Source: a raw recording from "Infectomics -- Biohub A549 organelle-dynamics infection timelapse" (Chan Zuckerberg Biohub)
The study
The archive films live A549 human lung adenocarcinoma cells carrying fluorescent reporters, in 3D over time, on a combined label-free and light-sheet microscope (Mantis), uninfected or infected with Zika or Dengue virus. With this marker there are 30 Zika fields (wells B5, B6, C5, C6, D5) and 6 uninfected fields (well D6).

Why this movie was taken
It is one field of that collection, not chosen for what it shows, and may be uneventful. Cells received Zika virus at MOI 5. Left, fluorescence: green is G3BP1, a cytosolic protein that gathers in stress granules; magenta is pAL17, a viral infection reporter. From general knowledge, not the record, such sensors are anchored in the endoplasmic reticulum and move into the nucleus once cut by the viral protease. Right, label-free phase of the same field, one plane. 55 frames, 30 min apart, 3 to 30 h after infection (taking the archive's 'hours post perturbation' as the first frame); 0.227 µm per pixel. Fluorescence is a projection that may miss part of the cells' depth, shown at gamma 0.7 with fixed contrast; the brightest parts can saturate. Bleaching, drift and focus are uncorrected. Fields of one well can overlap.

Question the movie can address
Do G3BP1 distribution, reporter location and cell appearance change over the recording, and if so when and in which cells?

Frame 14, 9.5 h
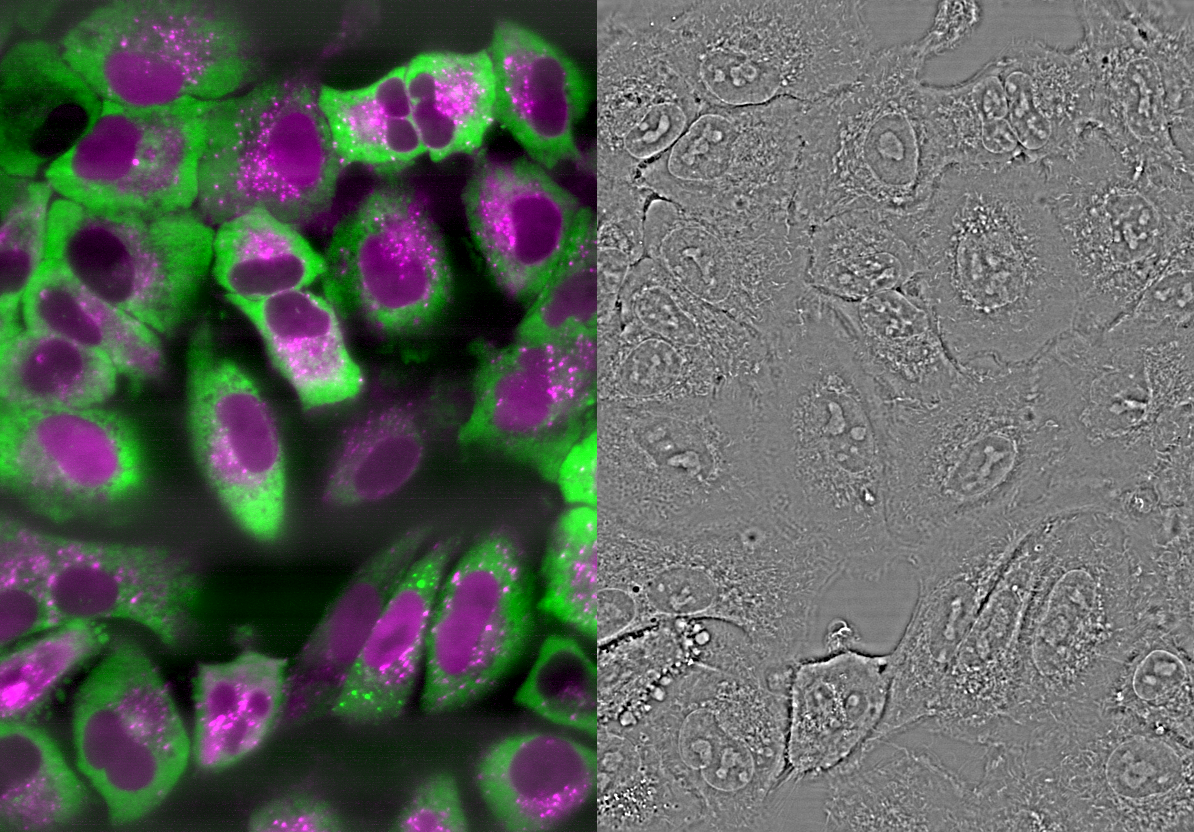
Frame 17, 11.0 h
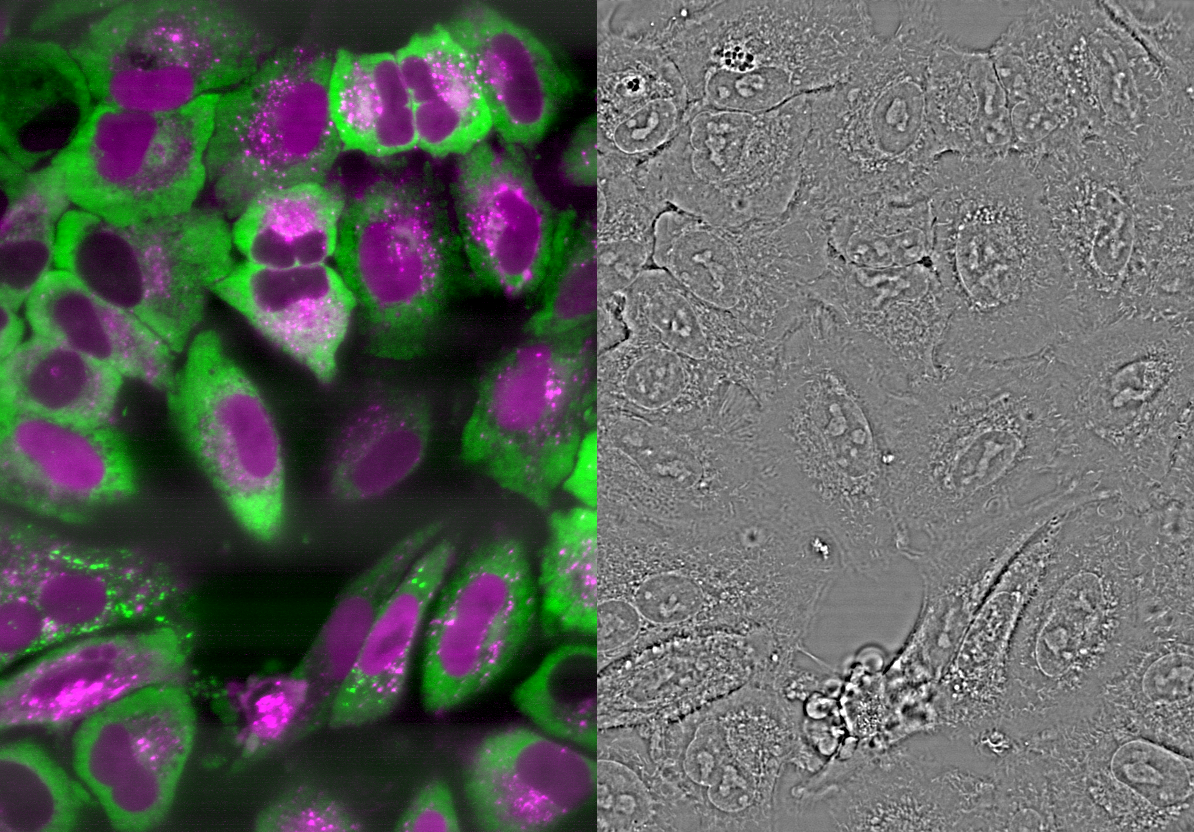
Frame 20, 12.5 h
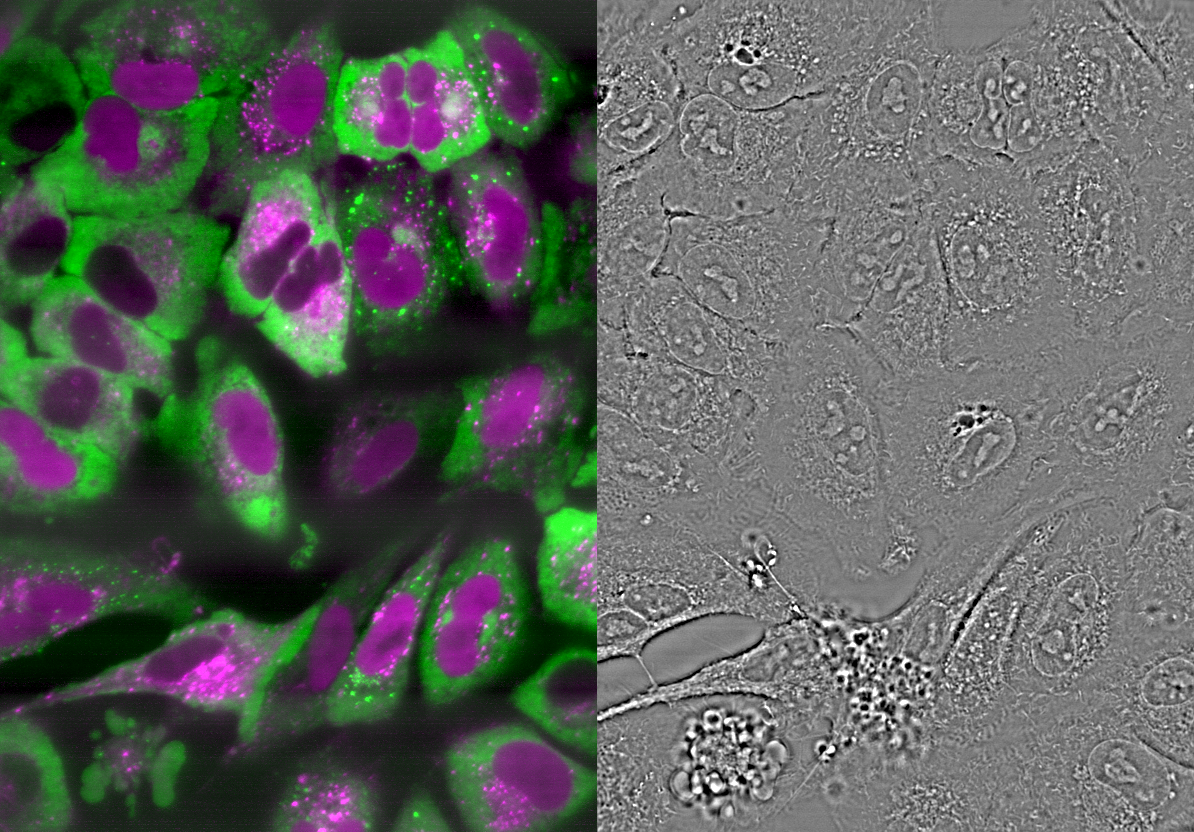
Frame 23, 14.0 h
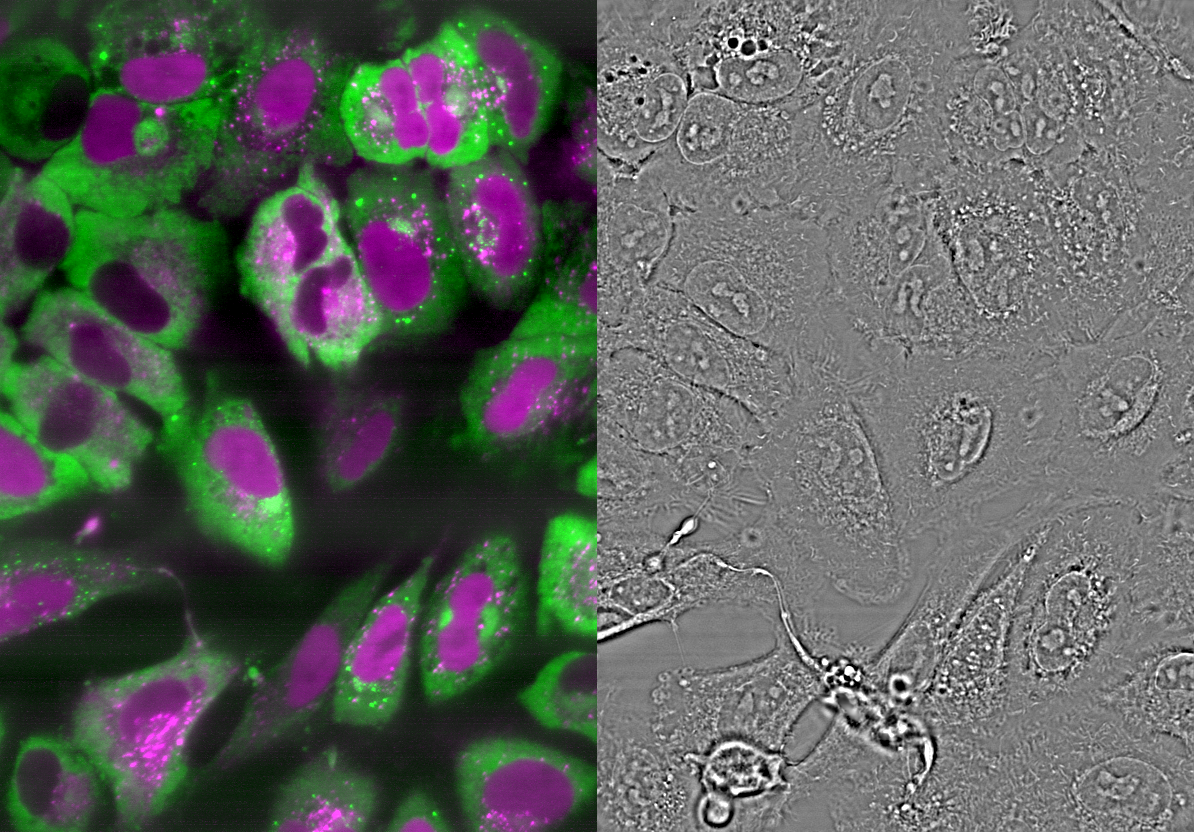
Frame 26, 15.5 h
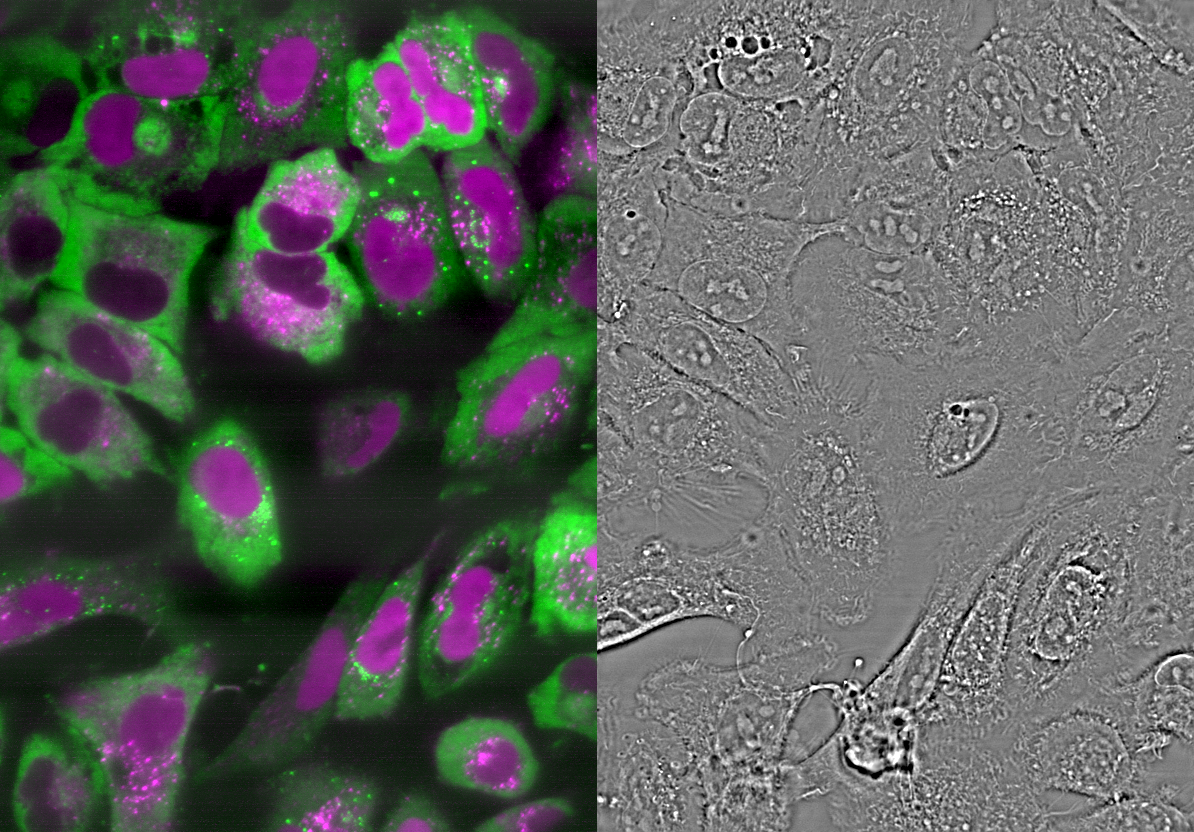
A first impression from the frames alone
A rounded, meshwork G3BP1 body forms repeatedly at the nuclear indentation and behaves unlike stress granules. Seen: in the upper-left cell a faint ring beside the nucleus at 9.0 h fills into a round, textured body by 13-15 h, brightens at about 20.5 h, then dims and breaks up by 23-25 h. The cell beside the central pair carries a reticulated patch that compacts at 24.5-25.0 h and loosens afterwards, while small round granules remain as a separate population. Rings or patches recur in several other cells with raised nuclear pAL17 and are not seen in the dim-nucleated left cluster. Known: Zika reorganises ER beside the nucleus, and reports conflict on whether G3BP1 enters replication sites. Inference: the body may be G3BP1 in or around a viral replication or assembly zone, with a lifecycle (ring, filling, compaction, dispersal) distinct from stress granules. An aggresome, or cytosol held between Golgi and ER membranes, would also fit.

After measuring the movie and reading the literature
G3BP1 bodies beside nuclei in Zika-infected cells
In some cells of all four Zika-infected fields examined, the host protein G3BP1 gathered in a patch or round body beside the nucleus, seen in neither of two uninfected fields from one well; in one cell it began as a hollow ring, filled, brightened and faded before the cell rounded up.

What cannot be tested comes first: nothing here marks viral RNA, viral proteins, ER or centrosome, so the first reader's link to a replication or assembly zone stays open. The one population test available, reporter in the nearest nucleus, did not separate well (38 body patches, median 0.39, 8 of them below 0.2; uninfected patches 0.24 with a 90th percentile of 0.59).

What is seen: in infected cells G3BP1 gathers beside the nucleus, often in its dent. Scored in shuffled patches, 39 of 462 from four infected fields (one probably debris; about 22 sites) and 0 of 186 from two uninfected fields of a single well showed it. Blinding was partial and patches repeat cells.

One cell gives the whole sequence. At 9-11 h it has a ring about 5 um across with a dim centre, inside a G3BP1-poor halo. This ring is no brighter than bright cytosol, so exclusion by membranes could explain it. By 14 h the filled body is 1.6 times the 90th percentile of everything around it, and 5.7 times at 20.5 h, near saturation; by 24.5 h it is back to 1.2, small granules are present and large vacuoles surround the nucleus. The cell rounds up at 25.5 h.

Three other cells were measured. The neighbour of the central pair carries a grainy patch, most compact at 25.0 h (4.8) and looser at 28-30 h (2.1-2.3), as the first reader said. A D5 cell builds a smooth 6-7 um ball that passes bright cytosol only after 14.5 h. An upper-right daughter barely exceeds it (1.5 at 22.5 h). In a C6 cell the patch is plainly a cluster of small granules. So a body distinct from stress granules is supported for the smooth examples only, and the ring-to-dispersal life cycle for 1 cell.

The signal is not reporter bleed-through: pAL17 falls where G3BP1 rises. The projection could fake a hollow centre or shift apparent brightness with depth, but hardly a body that lasts many hours.

Gathering of G3BP1 at the core of the Zika-remodelled perinuclear zone is my leading reading (about 50%, inference). An aggresome-like collection (25%) and granule clusters (20%) remain. The nearest opened paper, PMC6613768, already places G3BP1 with dsRNA, NS5 and envelope in fixed Huh7 cells; PMC10830107 found no enrichment in replication organelles of RNase L-deficient A549 cells. What is left as new is a live time course, possibly stage-dependent, which could reconcile them. The archive has no paper. Needed: dsRNA, NS3, ER, vimentin, a second granule protein, a cytosolic control and the z-stacks.

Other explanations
1. Aggresome or centrosomal collection of G3BP1, infection-induced but not viral, about 25%. For: central, round, in the dent. Against: fades within hours, hollow start in cell 1. Not separable without vimentin or gamma-tubulin.
2. Clustered stress granules, about 20% as the full explanation, likely true for some cells. For: grainy patches, granules present as bodies fade. Against: smooth body for hours with few granules in cell 1 and the D5 cell.
3. Cytosol trapped between membranes, or local thickness, about 5% for the late body, but fully able to explain the early ring. Against for late body: 1.9-5.7 times the 90th percentile of surroundings at best in 3 of 4 cells (1.5 in the fourth). No cytosolic control protein exists.
4. Display, bleed-through, focus or projection artefact alone, under 2%: lasts tens of frames, moves with the nucleus, absent from pAL17. The projection could still fake a hollow centre or change apparent brightness if the body moves in depth, and 30 min sampling can hide faster changes.

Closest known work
Nearest: PMC6613768 (opened): Zika, Huh7, MOI 5, fixed at one day; G3BP1 strongly colocalises with dsRNA, partly with NS5, and with envelope, and co-isolates with replication complexes (Figs 5, 6 by caption). Same: G3BP1 redistribution in Zika infection. Differs: fixed, other cell line; no ring, halo or time course in the passages read. Left as new: the live time course, with a hollow start and dispersal in 1 cell.
PMC10830107 (opened): RNase L-knockout A549, Zika, 24 h; about 10% of cells with canonical stress granules; G3BP1 not enriched in replication organelles (Fig 6). Same parental line, opposite result.
PMC10754076 (opened): live imaging of flavivirus ER clusters converging in perinuclear compartments of 50-300 um2; no G3BP1 in the passages returned.
PMC13517270 (opened at keyword passages): NS3-driven juxtanuclear replication-compartment-like structure; no G3BP1 passage returned.
PMC12282152 (not opened, abstract): an arterivirus recruits G3BP1 to replication sites without stress granules.
PMC11578589 (not opened, abstract): Zika and the IGF2BP2 complex in replication organelle formation.

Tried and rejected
Automatic contrast detectors returned hundreds of hits per movie in infected and uninfected alike, mostly ordinary cytosol; they served only as a source of shuffled patches. A check's montage was not scored. Nuclear segmentation mixed nuclei with gaps and matched 10 of 23 bodies. A second nuclear-reporter test did not separate bodies from uninfected patches well. The first ratio used a reference containing the dim halo and early re-centred off the body; replaced by a check. Absence in the dim-nucleated left cluster and the late left 'honeycomb' cell were checked by eye only. Shell versus ball cannot be judged from a projection.

